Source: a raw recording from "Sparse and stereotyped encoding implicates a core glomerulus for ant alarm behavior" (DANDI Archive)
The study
The authors image odour-evoked calcium signals in the antennal lobe, the brain's first smell centre, of living clonal raider ants (Ooceraea biroi). They ask how alarm pheromones are represented across its glomeruli, and how alike this is between individuals.

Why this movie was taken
It is one of many recordings, made with alarm pheromones, general odorants or paraffin oil (negative control) in several ants; it was not chosen for what it shows. This adult worker (97-104 days) received the alarm pheromone 6-methyl-5-hepten-2-one (48%) from 2.3 to 7.3 s. Olfactory sensory neurons express GCaMP6s (ObirOrco-QF2, 15xQUAS-GCaMP6s), brighter when calcium rises; their axons end in the glomeruli. Two-photon imaging of the right lobe: 40 volumes, about 1.2 s apart, 0 to 47.18 s. Each frame is a maximum projection of 8 of 33 planes (35-140 µm deep, 15 µm apart), so depth is lost. Left: fluorescence, dim planes brightened. Right: largest rise among planes over the first two volumes, black 0% or less to white +150%; falls are not shown, and movement or depth drift can cause speckle, patches or bright edges. Sideways movement was cancelled; bleaching was not corrected. Pixel 0.385 µm; each panel about 148 µm wide. Up is lateral and right anterior, but the picture may be rotated or mirrored.

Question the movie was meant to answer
Does calcium in the antennal lobe change around this odour pulse, and if so where, when and for how long?

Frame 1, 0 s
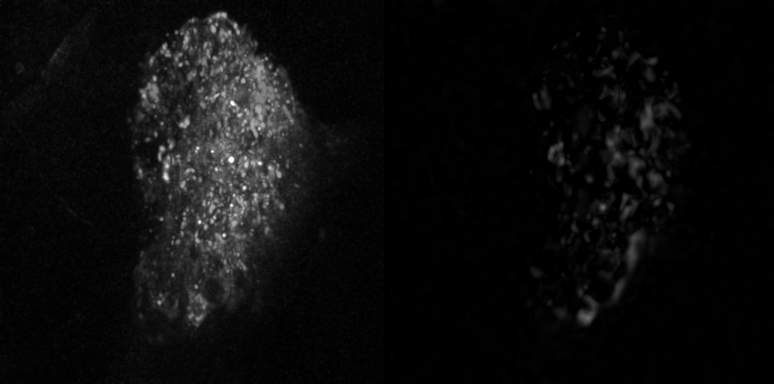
The ant's antennal lobe is at rest, with clean air reaching the antenna and the alarm pheromone still about two seconds away. Olfactory sensory neurons in the antenna send their axons here and sort themselves into glomeruli. In insects generally, neurons sharing a receptor converge on the same glomerulus; clonal raider ants have roughly 500. An odorant opens Orco-containing receptor channels, the neurons spike, and calcium enters their terminals, driving transmitter release onto projection neurons and local interneurons. Only the sensory neurons carry GCaMP6s, so this movie reports the lobe's input, not its output.

The labelled axons already outline an elongated, densely packed lobe, reflecting the indicator's resting fluorescence. The many bright puncta are probably axon swellings or terminals, perhaps with some autofluorescent granules; brightness alone does not mark them as active. The calcium-change panel shows only faint, scattered patches and a curved streak along one edge of the lobe. Because this volume is half of its own baseline, these are small differences between two pre-odour volumes, more likely slight tissue movement than firing, though spontaneous activity is possible.

The experiment asks whether 6-methyl-5-hepten-2-one recruits a few glomeruli or many, and how long their calcium stays raised.

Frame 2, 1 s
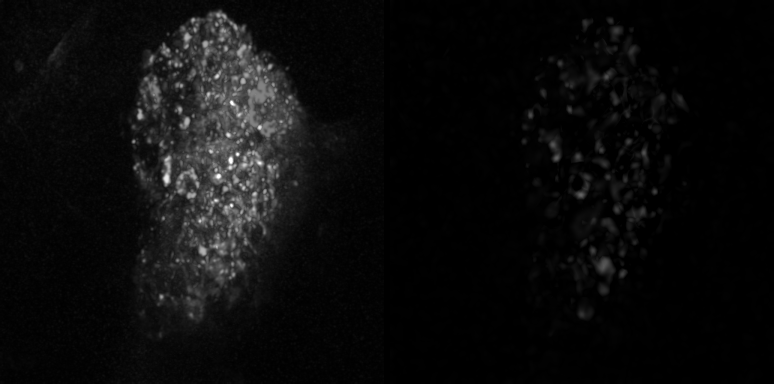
The lobe is still unstimulated: the pheromone valve opens about a second from now, so this second volume shows how much the sensory axons' signal varies without odour. The edge streak seen at 0 s has gone, and other small spots and a ring have appeared elsewhere, none much stronger than before. With only these two volumes forming the baseline, whatever is brighter in one must be dimmer in the other, so this exchange is built in and is not a wave of activity.

In the fluorescence itself, a ring about 10 µm across and some puncta have become visible while others fade, across much of the lobe. That suggests the tissue shifted slightly in depth, perhaps with pulsation or muscle movement, bringing different axon swellings into the sampled planes. The ring could be sensory terminals around the rim of a glomerulus, an arrangement known in other insects. Spontaneous firing may contribute, but no glomerulus-sized region brightens convincingly. An odour response must exceed this scatter and persist over several volumes.

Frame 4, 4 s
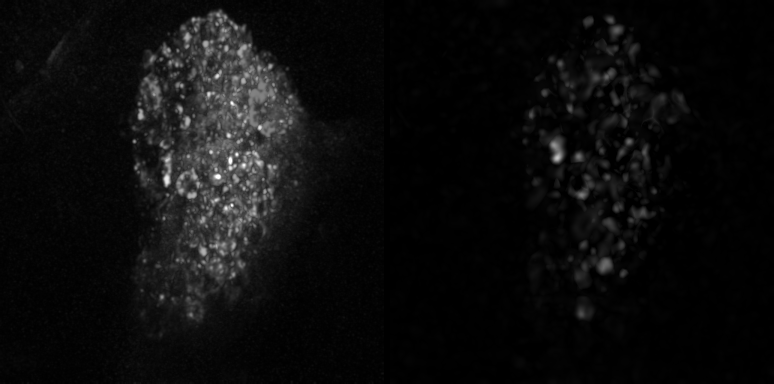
The alarm pheromone valve has been open for just over a second, yet the sensory axons show no clear lobe-wide calcium rise. The best candidate for an early response is one patch of roughly 6 by 10 µm near the lobe's margin, about 15-20 µm from the ring. It is small enough to be one glomerulus or part of one, and it has become the strongest increase. If real, axons sharing a receptor for this ketone may be spiking and letting calcium into their terminals.

However, the patch was already faintly raised before the odour and grew from there. It lies in dim tissue beside a bright elongated structure, where a small depth shift could produce a large percentage change.

Elsewhere, the ring and many of the pre-odour spots persist and slightly strengthen. That favours a lasting depth drift over the brief pulsation suggested at 1 s. Odour delivery, receptor activation and GCaMP6s all add delay, so little change elsewhere does not yet mean no response.

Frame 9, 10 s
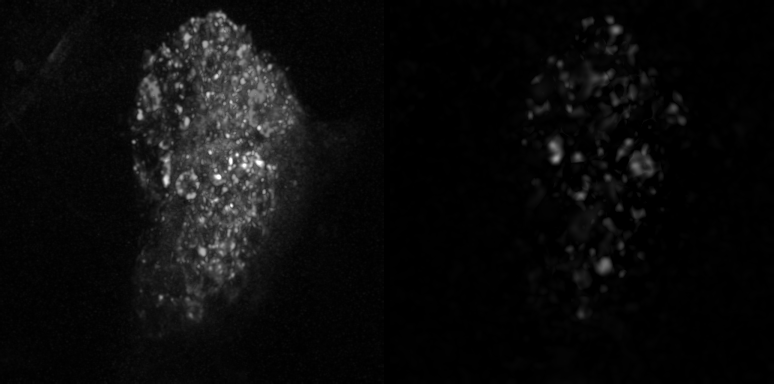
A compact group of sensory axon terminals has now gained calcium, the best candidate so far for an odour response. Across the lobe from the 4 s patch and about 30 µm from it, a rounded area roughly 10 µm wide appears at 8 s and strengthens by 10 s, while puncta at the same site brighten in the fluorescence. Its size and outline fit one glomerulus, probably filled by axons sharing a receptor. Most neighbouring structures do not change with it, which argues against a depth shift.

The rise becomes clear only just after valve closure, about six seconds after opening. In another recording of this ant with the same ketone, the same site starts to rise with the same delay, so chance spontaneous firing is unlikely. In two other ants given this ketone, a different glomerulus responds by about 5 s, so late odour arrival alone is also a poor explanation. Gradual recruitment of slow receptors or an odour-off response fits better. A few spots near the lobe's edge also strengthen, less convincingly.

The 4 s patch now looks a poor candidate: it stays raised and fluctuates together with the weak spots across the lobe, more like drift. Most of the lobe remains unresponsive.

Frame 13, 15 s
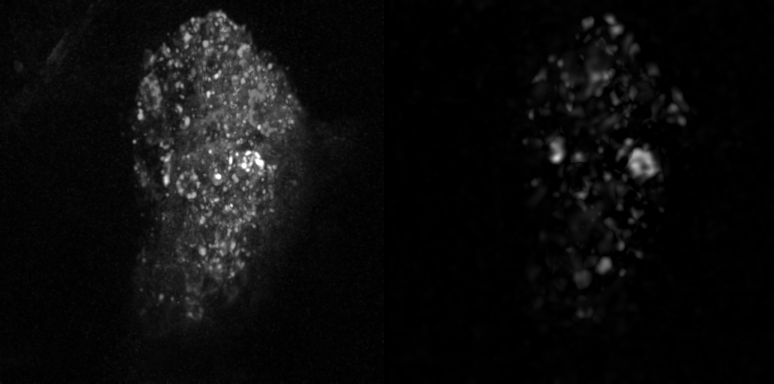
The sensory axons of the 10 s candidate glomerulus keep gaining calcium, although the valve closed more than seven seconds ago. Their signal climbs through successive volumes to the lobe's strongest increase, roughly doubling since 10 s, and the same cluster of puncta brightens in the fluorescence. The outline stays about 10 µm wide with a weaker centre, suggesting terminals concentrated around the glomerular rim. Little spreads to adjacent glomeruli, as expected if one receptor type's axons are active.

GCaMP6s decay would prolong a signal but not keep raising it, so calcium entry is probably continuing. Ketone lingering in the tubing or on the antenna could drive this; an odour-off response remains possible. The 4 s patch rises too, but by less than half as much and without brightening in the fluorescence, so a depth shift common to the lobe explains the rise poorly.

A diffuse area about 35-40 µm away and a small spot near the lobe's narrow end also strengthen weakly, perhaps weaker inputs or drift. Most of the lobe shows no clear increase.

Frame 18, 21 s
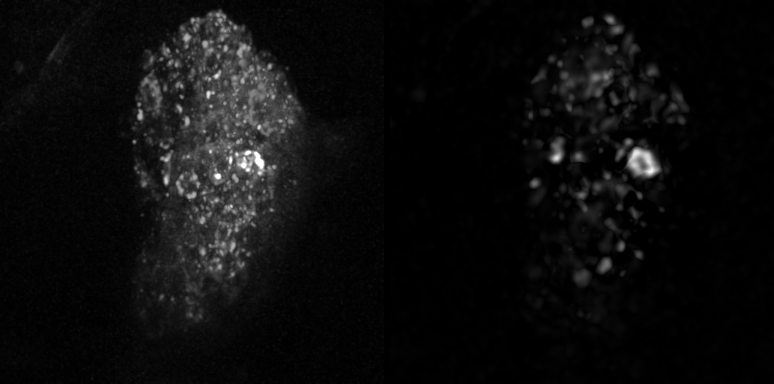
The sensory axons of the candidate glomerulus are still accumulating calcium almost 14 seconds after the valve closed. Their signal climbs in small steps, with its rim nearing the +150% limit in places. The rim gains most and the centre least, sharpening the ring. Terminals may therefore be concentrated around the glomerulus, with unlabelled dendrites of projection neurons and local interneurons in the core. However, the same site is evenly filled at this time in another recording of this ant with the same ketone, so the ring partly depends on the slice sampled.

The outline hardly widens and no neighbouring glomerulus joins, so the activity stays within one input channel. The 4 s patch stays roughly level over the same period. The diffuse area noted at 15 s creeps up slightly, in step with the general speckle, and its small rise is far short of the ring's.

Such a slow climb does not resemble a brief response decaying after odour removal. It recurs in the ant's other ketone recording, which makes spontaneous firing unlikely. Lingering ketone that keeps receptors open, or slow calcium loading in these terminals, remains plausible.

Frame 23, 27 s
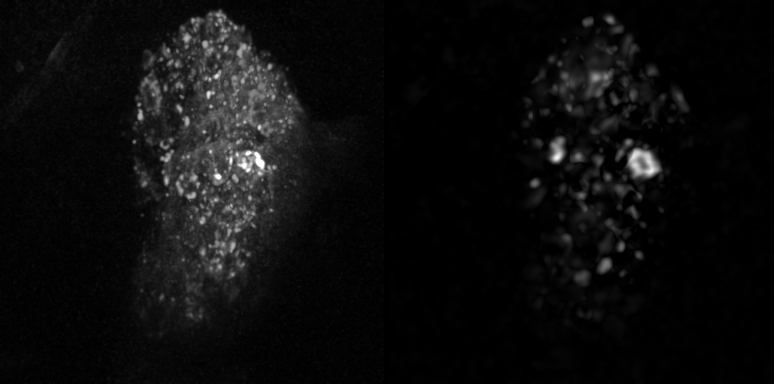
The sensory axons of the candidate glomerulus have stopped accumulating calcium and now hold it at a high plateau, almost 20 seconds after the valve closed. Their rim stays strongly raised, with at most a slight dimming, while the weaker core and the outline barely change. GCaMP6s normally fades within a few seconds once calcium falls, so the indicator alone should not sustain this. Calcium entry probably now roughly balances pumping and extrusion in the terminals, as tonic firing driven by lingering ketone could produce. In Drosophila, calcium in these terminals stays high through two minutes of odour (PMC6581506), so a steady plateau needs no unusual firing. Slow bleaching could hide a small further rise.

No neighbouring glomerulus joins or drops out. The 4 s patch regains a little of its earlier loss but flickers between volumes without a matching plateau, so it still reads as drift. A second recording of this ant with the same ketone reaches a similar plateau at the same site by this time, which favours odour drive over persistent spontaneous firing or a local tissue shift. It does not show what keeps the calcium high.

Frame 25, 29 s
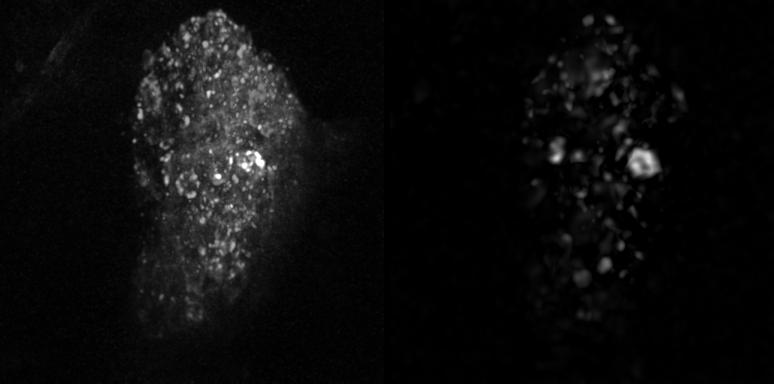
A second small group of sensory axons begins to gain calcium, about 16 µm from the candidate glomerulus. It was silent at 27 s, is faintly raised at 28 s and stronger at 29 s, and fine puncta at the same place brighten in the fluorescence. Its rise starts one volume before the rest of the lobe dims, so a tissue shift alone explains it poorly.

The candidate glomerulus still holds its calcium high, about 21 seconds after the valve closed, but the plateau is slightly uneven. Its core filled a little at 28 s, then the rim dims by roughly a seventh at 29 s, so the ring looks less hollow without widening. This could be the first sign of calcium extrusion overtaking entry. However, the 4 s patch and many weak spots dim in the same volume, and the puncta pattern across the lobe changes more than usual. A slight depth shift, sampling a different slice through the glomerulus, explains this better than a change in firing; bleaching alone would not brighten the core.

Calcium entry therefore probably continues in the candidate glomerulus. A real decline should persist in later volumes, whereas a brief tissue movement should reverse.

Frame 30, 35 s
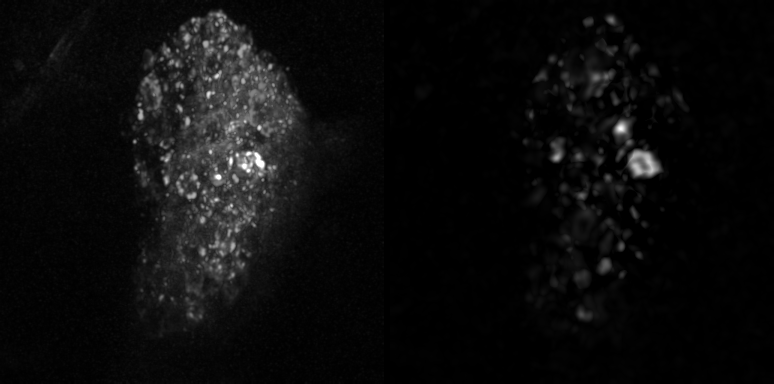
A second small group of sensory axons clearly gains calcium, about 16 µm from the candidate glomerulus centre to centre. The faint spot there at 29 s more than doubles within one volume and then stays raised through 35 s, peaking near 34 s at roughly +130%. It is only about 6 µm wide, so it could be a small glomerulus, part of one or a terminal cluster. A clump of fine puncta brightens with it in the fluorescence, which favours calcium over a shift in dim tissue.

This onset, more than 20 seconds after valve closure, is too late for a simple odour-on response and much sharper than the ring's slow climb. In another recording of this ant, the same puncta are already bright before the odour and then fade, so this group's activity is not tied to the pulse and is probably spontaneous. The ring behaves differently: it rises with the same delay in both recordings.

The candidate glomerulus keeps a plateau about a tenth below its earlier level. Its core is still a little filled, so the change at 29 s reversed only partly: a small lasting depth shift or a slight fall in calcium could explain this. The 4 s patch still flickers. Activity is no longer confined to one input channel.

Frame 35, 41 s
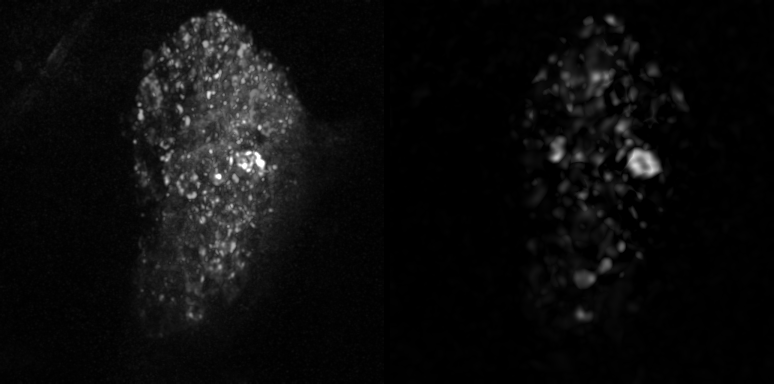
The second, smaller group of sensory axons loses about half its calcium signal, while the candidate glomerulus keeps its own high almost 34 seconds after the valve closed. The small spot dims between 35 and 41 s, until it is little stronger than the weak patches around it, and its puncta fade in the fluorescence too. A rapid rise followed by a fall over several seconds fits a short burst of firing, after which the terminals pump calcium out and GCaMP6s unbinds. Such a late burst is probably spontaneous.

If so, the indicator can lose half its signal here within about six seconds. That strengthens the view that calcium entry continues in the candidate glomerulus, whose rim and weaker core barely change. Lingering ketone acting on a slowly deactivating receptor could sustain it. In two other ants given this ketone, a faster glomerulus declines over these tens of seconds while a slower one stays high, so persistence probably depends on the receptor channel and not only on odour left in the air.

A rounded patch toward the lobe's narrow end strengthens modestly, in a single step at 39 s, and then stays flat, more like a small movement than a calcium rise.

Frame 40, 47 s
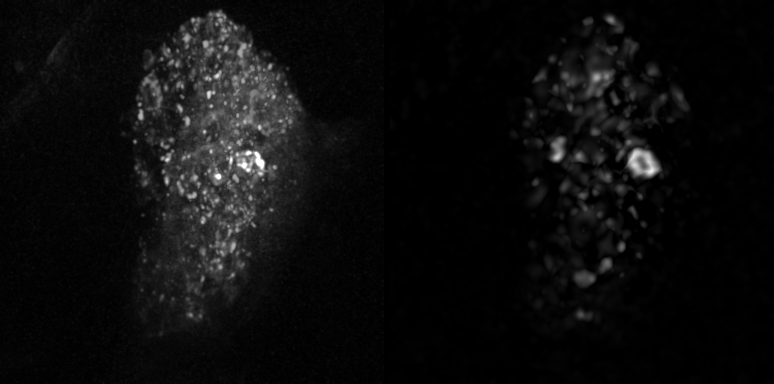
The sensory axons of the candidate glomerulus still hold their calcium high when recording ends, almost 40 seconds after the valve closed. Their bright rim, weaker core and outline match those at 41 s, with only small flicker, so calcium entry still seems to balance extrusion. The second group of axons has faded into the weak background, so its late signal was transient. The patch toward the narrow end dims slightly instead of continuing to grow, and the 4 s patch flickers without a trend; both fit drift.

Over the whole trial, one glomerulus-sized input clearly rose from about 8 s, climbed for over ten seconds and then stayed raised; its full duration is unknown because no return to baseline was seen. Most of the lobe showed no convincing rise. The same site does the same in another recording of this ant with the same ketone, and shows no such climb when the ant is given isopropanol, although the tissue moved more in that recording. An odour-linked response, perhaps through a slow receptor type with lingering ketone, is therefore more likely than chance spontaneous firing or a local tissue shift. Paraffin oil controls in this ant would still be needed to exclude an effect of the air pulse or solvent.

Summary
The ant's olfactory sensory neurons carry odour signals into the antennal lobe, where, in insects generally, axons sharing a receptor converge on one glomerulus. GCaMP6s reports calcium in these axons, so the movie shows the lobe's input. Before odour (0-1 s), only weak, scattered differences appear, mostly from a small depth shift after the first volume. During the pulse (2.3-7.3 s), no lobe-wide rise develops; the patch suspected at 4 s fluctuates with the lobe's general speckle and behaves like drift. From about 8 s, axon terminals in one area roughly 10 µm wide, probably a single glomerulus, gain calcium. Their signal climbs to about 21 s and stays high, slightly lower after 29 s, to 47 s. The rim gains more than the core, and adjoining glomeruli do not join. A second, smaller axon group about 16 µm away starts to brighten at 28 s, jumps by 30 s, peaks near 34 s and fades by 41-47 s. Elsewhere, no rise stands out convincingly from tissue movement.

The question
Largely answered. Sensory-axon calcium changes around the pulse in one glomerulus-sized area: it is flat until 7 s, raised from 8 s, near its maximum at 21 s and still high at 47 s. The rise lasts at least 38 s, with no return to baseline recorded. Another recording of this ant with the same ketone shows the same site, delay and plateau, and an isopropanol recording, though less steady, shows no such climb there. The ketone is therefore the likely cause, but no paraffin oil trial was compared. The second spot is probably unrelated: in the other ketone recording, the same puncta are bright before the odour and then fade. Two other ants given this ketone also show a slow, lasting site, plus a faster one active by about 5 s; no convincing fast response is seen here. Widespread strong activation is not seen, as for other alarm pheromones in this species (PMC11265976), but weak responses, decreases and responses in planes not shown could be missed.

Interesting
1. The main glomerulus starts about six seconds after valve opening, climbs for over ten seconds, then holds its calcium. Since other ants' faster glomeruli respond within the pulse and then decline, delivery delay or lingering odour alone explains this poorly. A slowly activating and deactivating receptor, or slow loss of presynaptic inhibition, could. The time course is clear and repeats; the mechanism is uncertain. Measured odour at the antenna, longer recording, antennal recordings and GABA receptor blockers would help.

2. Its rim gains more calcium than its core, suggesting that sensory terminals surround unlabelled dendrites. Confidence is low, because the same site is evenly filled at 20 s in the ant's other ketone recording, so the section sampled and uneven baseline brightness contribute. Finer depth sampling with labelled projection neurons would test this.

3. The second spot rises within two or three volumes and fades with a half-time of about six seconds, and its puncta brighten and fade in the fluorescence too. A spontaneous burst in another input is likely, because its timing differs between recordings, though a leftover response to an earlier stimulus could explain the brightness there. Longer odour-free imaging, before and after antennal nerve cutting, would test this.

